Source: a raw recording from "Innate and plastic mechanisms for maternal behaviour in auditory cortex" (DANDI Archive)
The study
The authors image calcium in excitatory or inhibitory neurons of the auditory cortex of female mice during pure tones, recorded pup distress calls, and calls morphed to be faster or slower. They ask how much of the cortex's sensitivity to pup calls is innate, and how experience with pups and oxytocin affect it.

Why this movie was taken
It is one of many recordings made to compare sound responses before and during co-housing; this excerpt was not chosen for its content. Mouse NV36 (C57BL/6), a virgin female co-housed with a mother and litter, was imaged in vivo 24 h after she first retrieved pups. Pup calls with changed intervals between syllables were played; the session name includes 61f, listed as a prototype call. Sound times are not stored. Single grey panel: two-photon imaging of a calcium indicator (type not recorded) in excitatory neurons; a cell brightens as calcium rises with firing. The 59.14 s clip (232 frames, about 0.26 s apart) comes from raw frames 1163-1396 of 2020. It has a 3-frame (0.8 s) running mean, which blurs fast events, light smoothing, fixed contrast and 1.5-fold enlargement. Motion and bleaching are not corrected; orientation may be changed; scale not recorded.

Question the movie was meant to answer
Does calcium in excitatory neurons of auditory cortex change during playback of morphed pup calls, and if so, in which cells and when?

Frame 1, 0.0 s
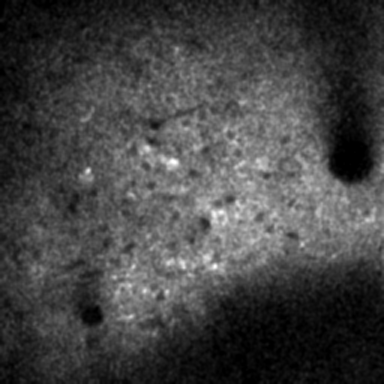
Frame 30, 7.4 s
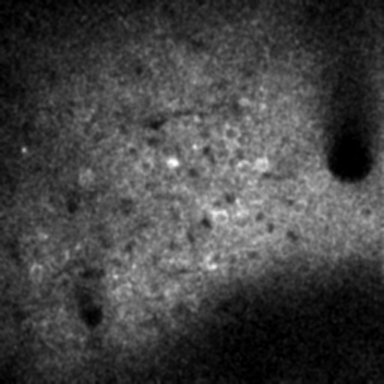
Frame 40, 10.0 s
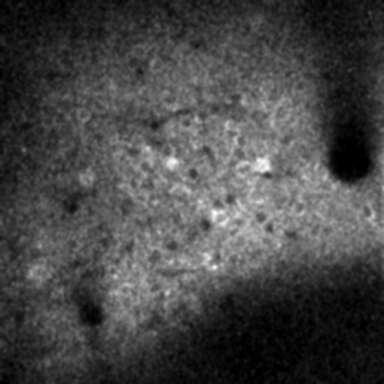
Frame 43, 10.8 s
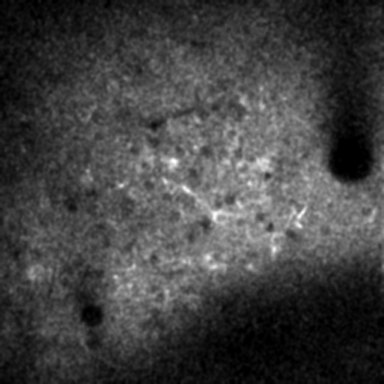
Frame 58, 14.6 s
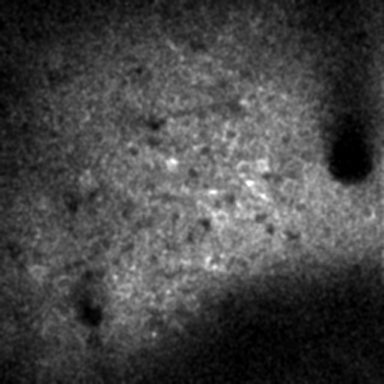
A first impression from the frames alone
One cell fires at steps of about 10 s, as if on a cycle with one beat missed. Frames: the same body lights at about 0.6, 9.7 (weak), 20, 30 and 50.7 s, with nothing seen near 40 s, while the steady soma beside it persists. Known: a calcium transient lasting a second or two fits a short burst of spikes. Inference: a response to one item in a regular playback cycle, or an infra-slow internal rhythm, would give such timing. The missed beat falls while a nearby neuron is in its giant event and clearing it, which may be coincidence. Weakness: five events, one weak, and the pattern was noticed afterwards.

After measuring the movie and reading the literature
A neuron fires on a ten-second playback grid
One auditory cortex cell in a co-housed virgin mouse lit up in five of six slots spaced 40 frames (10.2 s) apart and, in the next session, in six of six slots at nearly the same position counted from the start of the file, which points to an ordinary response to the repeated sounds, although the sound times themselves are not stored.

Not testable: alignment to the sounds or to silence, since sound times are not stored. The claim of playback locking is therefore inferred.

Seen: one soma beside a thin vessel brightens in five of six slots, near frames 1, 37, 78, 117.5 and 199, four strongly and one weakly. The best grid is 39.8 frames, and its empty slot at frame 158 holds no more than a noise-sized bump. Random events would fit a grid this well in 0.2-0.7% of cases. The steady neighbour does not share the beat.

Could the processing have made it? The 3-frame average spreads an event over about a second and blurs its timing by a frame; it cannot create a 40-frame spacing. Smoothing, enlargement and fixed contrast act alike on all places and times, and clipping only flattens peaks. Excerpting means that only about six of some fifty slots per session were seen, so regularity elsewhere is unknown. Drift is at most 1.1 px and does not follow the beat.

Playback or own rhythm? The clips' raw frame numbers give a common clock. The main cell rises close to multiples of 40. At the 48 h stage the cell at the matching place, after a 20-px field shift, rises in six of six slots, one 4.5 frames late; in a second mouse one cell rises in three of five slots, weakly in one, not in another. The odds of landing on the shared phase by luck are 0.043 and 0.016. At the preset threshold the 40-frame sites in these three movies all sit at that phase.

Against: two other pup-call movies show no clear locked cell, although NV50 has a weak candidate. Most events in the main field are not locked. The scan also finds sites at other periods, including in the tone movie; a looser threshold passes many phases, and a stricter one loses the second mouse's cell. The strongest support is thus the repeat in the same cell, and the second mouse is helpful but thinner.

Conclusion: an ordinary sound-evoked response, about 93% likely, claimed for this one cell. The cause of the weak and missing beats is untested: tempo preference, trial failure, focus and the neighbour's giant event all remain, with failure the simplest, since variable responses to repeated sounds are well described in auditory cortex (PMC12685297). The source study was built to measure such responses, but its text could not be opened. Nothing biological is left as new; the likely trial clock is a practical by-product.

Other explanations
1. Internal rhythm near 10 s: explains regular spacing in one clip, but must also match 40 frames in three recordings and hit the same phase (luck 0.043 and 0.016). About 3%. 2. Chance regularity in one clip: p 0.002-0.007, then repeated in the same cell at 48 h, 6 of 6 slots. About 1%. 3. Scanner, averaging, clipping or enlargement artefact: see the full report; one soma-sized site, calcium-like decay, missed slots, and weak whole-field correlation at lag 40 (0.22 main, 0.10, -0.05). Under 1%. 4. Sound-triggered movement or arousal rather than hearing: image shifts do not follow the beats (up to 0.8 px before beat 79; 1.1 px at frames 162-167), but behaviour was not available. About 2%. For the missed beat only: neighbour's giant event (begins about frame 147) is one coincidence in one slot, cannot be tested; the NV54 cell also misses a slot. Brief focus change cannot be fully excluded: the steady soma dips at frames 155-156, as it does at other times.

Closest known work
Nearest opened: PMC12685297 (opened) states that repeats of the same sound in mouse auditory cortex activate different sparse ensembles with high trial-to-trial variability, seen with two-photon calcium imaging; same in kind as a responsive cell with weak and missed trials; differs in using tones and holographic stimulation, not pup calls. PMC5830453 (opened): sparse, heterogeneous pup-call responses, patch recording. PMC11538960 (opened): two-photon responses to repeated syllables at 5 s intervals in young mice. PMC8387235 (opened): pup-call responses rise in co-housed virgins, tetrodes and photometry. PMC13321355 (opened): whole-brain pup-call responses. Source PMC7677212: could not be opened. PMC2214813: search hit only. Left as new: nothing biological; only the recovery of a likely trial clock for these files.

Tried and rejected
Pooled event phases: no clustering near phase 0 in the main movie (43 events, resultant 0.24) or the others (0.07-0.32), so locking belongs to rare cells. Lag-40 autocorrelation: the count of high-correlation pixels peaks near 40 in the 48 h and NV54 movies but not in the main, NV50, NV39 or tone movies, and is partly due to slow drift, e.g. x 225, y 162 at 48 h. Scan over periods 30-50 at three thresholds: not uniquely 40 (details under best explanation). Third NV54 event is slow and starts late, its weak event is about 40 grey levels, its missed slot shows a slow 20-level swell. Trial-order tuning: not resolvable.

